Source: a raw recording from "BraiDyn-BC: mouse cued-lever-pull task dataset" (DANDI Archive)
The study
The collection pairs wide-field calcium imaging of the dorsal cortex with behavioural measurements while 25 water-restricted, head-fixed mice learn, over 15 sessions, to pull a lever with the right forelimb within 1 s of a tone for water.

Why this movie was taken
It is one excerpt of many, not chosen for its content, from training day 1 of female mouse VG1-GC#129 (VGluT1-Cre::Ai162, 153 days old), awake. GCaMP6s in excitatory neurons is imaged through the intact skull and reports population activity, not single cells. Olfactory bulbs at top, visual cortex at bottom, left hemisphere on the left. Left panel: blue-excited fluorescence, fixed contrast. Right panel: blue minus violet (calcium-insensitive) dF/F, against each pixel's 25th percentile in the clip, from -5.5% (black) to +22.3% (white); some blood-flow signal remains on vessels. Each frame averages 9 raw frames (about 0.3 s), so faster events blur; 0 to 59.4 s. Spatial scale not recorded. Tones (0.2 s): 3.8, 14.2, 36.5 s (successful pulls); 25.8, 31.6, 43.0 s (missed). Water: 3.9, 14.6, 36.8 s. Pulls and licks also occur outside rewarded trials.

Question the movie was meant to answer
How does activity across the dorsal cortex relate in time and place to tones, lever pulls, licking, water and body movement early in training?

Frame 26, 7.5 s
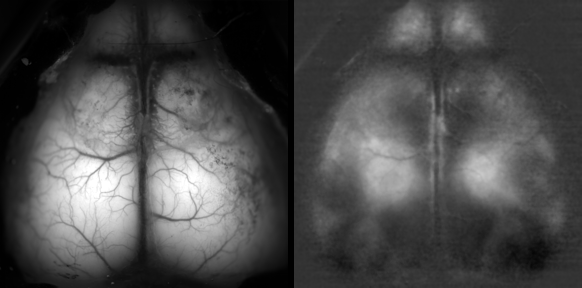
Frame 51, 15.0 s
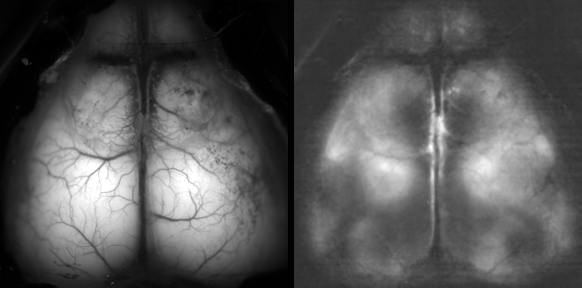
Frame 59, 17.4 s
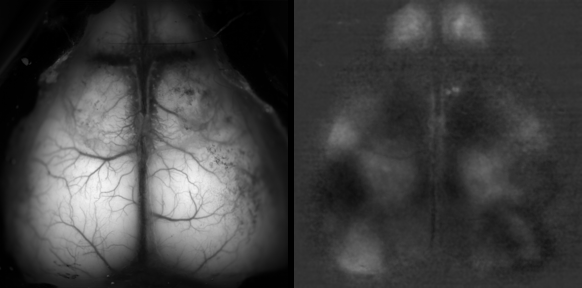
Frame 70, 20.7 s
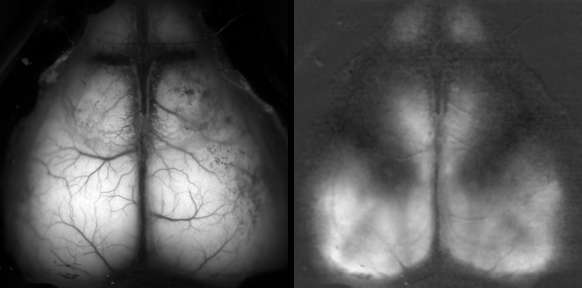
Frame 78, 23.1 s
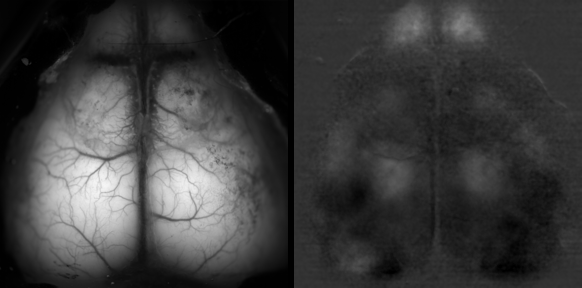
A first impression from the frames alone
A retrosplenial-visual-frontal surge clusters at the start of self-initiated movement and is followed by body-sensory activation. The frames show retrosplenial, visual and medial frontal neurons rising together at 3.3, 20.7, 35.4-36.6, 42.3 and 55.2-55.8 s, each time with hindlimb-trunk cortex low, before mouth and limb areas take over. The notes count nine of twelve retrosplenial peaks within about 0.3 s of a lick or pull bout onset, and several surges begin before any tone. Widespread cortical activity before self-initiated movement is known; a midline-visual stage that is handed over to body-sensory cortex is less expected in a novice mouse. By inference it could be preparation, an arousal shift, or a response to body movement that lick and lever sensors miss.

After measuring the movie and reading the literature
Midline cortex bursts as mice start moving
In three mice, a brief flare of activity along the cortical midline, often shared with visual cortex at the back, tended to come as the animal broke rest to lick or pull a lever, but flares with no recorded movement near them were not followed within about a second by a rise in hindlimb-trunk cortex.

What could not be tested comes first. The clips hold no pupil, face or paw video, so true movement onset and arousal are unknown; lick and lever contact are late markers, since paws and nose move before the pull.

What is seen: in this novice mouse retrosplenial, visual and medial frontal cortex flare together at 3.3, 20.7, 36.6, 42.3 and 55.2 s in both hemispheres. Hindlimb-trunk cortex is clearly low at four of these; at 36.6 s it is near its mean. The implied violet trace is flat at the peaks, but small image shifts correlate with the signal, so a minor motion contribution is not excluded.

The timing claim holds. Nine of twelve retrosplenial peaks lie within 0.45 s of a lick or pull onset, against about one in four by chance (p=0.013). The test holds in five of six movies; the day-11 movie fails. With cued events removed it holds in four of six, and not in mouse #53. Retrosplenial and medial frontal cortex carry the effect; visual peaks cluster in only two of six movies. Peaks come just after sensor contact and their rise about 0.2 s before. Of 21 peaks strictly before an onset, 18 lie in the later half of the rest.

The hand-over claim is not supported as stated. Retrosplenial cortex rises before hindlimb cortex in 51 of 55 onsets, but random onsets give that order 78% of the time; the excess is modest (p=0.018) and the lag not significant (p=0.078). None of 11 surges without nearby licking or pulling was followed by a hindlimb rise within 1.2 s; 3 of 11 had a lateral rise. Against a clean separation, all 11 came 0.75-2.45 s before some movement, and body rises were larger with a surge in all three day-1 movies, with no significant pooled difference. Hindlimb is uncoupled from the surge only in mouse #129; in the other two mice it rises with it.

The best account is a rest-to-movement transition event, by inference from arousal or small unmeasured movement (about 60%). Preparation remains possible. Projection is not involved; 0.3 s averaging blurs order by a frame, and one-minute excerpts from three mice limit counts.

The source paper averages these areas around the pull in one session without describing surges. The nearest paper opened, PMC12871110, ties retrosplenial motifs to the second before spontaneous paw movement; PMC5883328 ties a brief V1 rise to running onset. What is left as new is small: isolated surges without a hindlimb sequel, 11 events. This is a new case of a known kind.

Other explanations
1. Reaction to whisking, twitch or posture missed by the sensors (about 45% as contributor; overlaps the main account). For: lead only about 0.2 s; forepaws and nose move before pulls. Against: 0 of 11 isolated surges led to an HL rise; whisking not excluded.
2. Preparation for the act (about 20%). For: all 11 isolated surges precede an onset by 0.75-2.45 s; late-rest clustering of pre-onset peaks; larger body rise with a surge in the three day-1 movies. Against: most onsets lack a peak in main (5 of 12 uncued); in rests this busy an onset within 2.5 s is common; rise with RSC size weak (rho 0.19, p=0.11).
3. Quiet-wake retrosplenial event such as around awake hippocampal ripples (about 15%, isolated surges). For: stillness before, largest pre-ripple depolarisation in agranular RSC, EMG sometimes after. Against: no hippocampal recording; effect there mostly suppression.
4. Tone response: not sole cause; survives removal of cued events in 4 of 6 movies, not in mouse #53.
5. Light to the eye: task in darkness, eye gaps sealed; leak untested.
6. Blood flow, motion or processing (about 5-8%): blue rises without violet in main; shift-RSC correlation 0.2-0.65 in five of six movies not fully excluded. The 0.3 s averaging blurs order by up to one frame and the 25th-percentile baseline only offsets values. A one-minute excerpt limits counts.
7. Chance: p 0.006-0.013 in five of six movies, uncorrected.

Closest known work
Nearest: PMC12871110 (opened), Shank3 preprint. Wide-field motifs include retrosplenial, visual and parietal-retrosplenial bursts; associative motifs 5 and 10 are preferentially active 1 s before spontaneous forepaw movement in wild types, read as associative preparation passing to motor execution. Same: retrosplenial activity before uncued movement. Different: correlation-based (r about 0.1), no test of what follows a burst without movement. Left as new: only that last test, 11 isolated surges.
PMC9671502 (opened): self-initiated lever pulls; retrosplenial, motor and limb averages fall from -5 s before rewarded pulls; motor and limb rise from -2 s before paw movements. No brief midline surge in the passages read.
PMC5883328 (opened): V1 and auditory depolarise at running onset then hyperpolarise, barrel cortex and LM only hyperpolarise; attributed to arousal. Retrosplenial not found by the word search.
PMC10120783 (opened): widespread ramp to spontaneous locomotion onset; retrosplenial-visual connectivity rises at starting.
PMC10592480 (opened): state changes before locomotion; no midline surge in the passages read.
PMC9876570 (opened): awake ripples and retrosplenial cortex.
PMC13313688 (opened): after a tone, auditory, then RSC, medial M2, then orofacial cortex; cued, trained.
PMC13738511 (abstract only): resting rotational dynamics predict cue-evoked pulls.

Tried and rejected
My first version said body-sensory cortex rises equally without a surge (HL p=0.47, LAT p=0.44). Withdrawn: confidence intervals are wide, "without" onsets still contain RSC rises, and the three day-1 movies go the other way. Cross-correlation RSC-to-HL in main: r=0.29 at 1.5 s, below the shuffled 95% bound of 0.35; LAT 0.37 against 0.33; other6 no lead. HL-minus-RSC Wilcoxon p<0.0001 replaced by the shifted-onset null because that null is itself RSC-first. Visual cortex as an equal partner in onset clustering: only 2 of 6 movies. Not run: pupil, face and paw video, unaveraged frames, atlas registration, multiple-comparison correction.

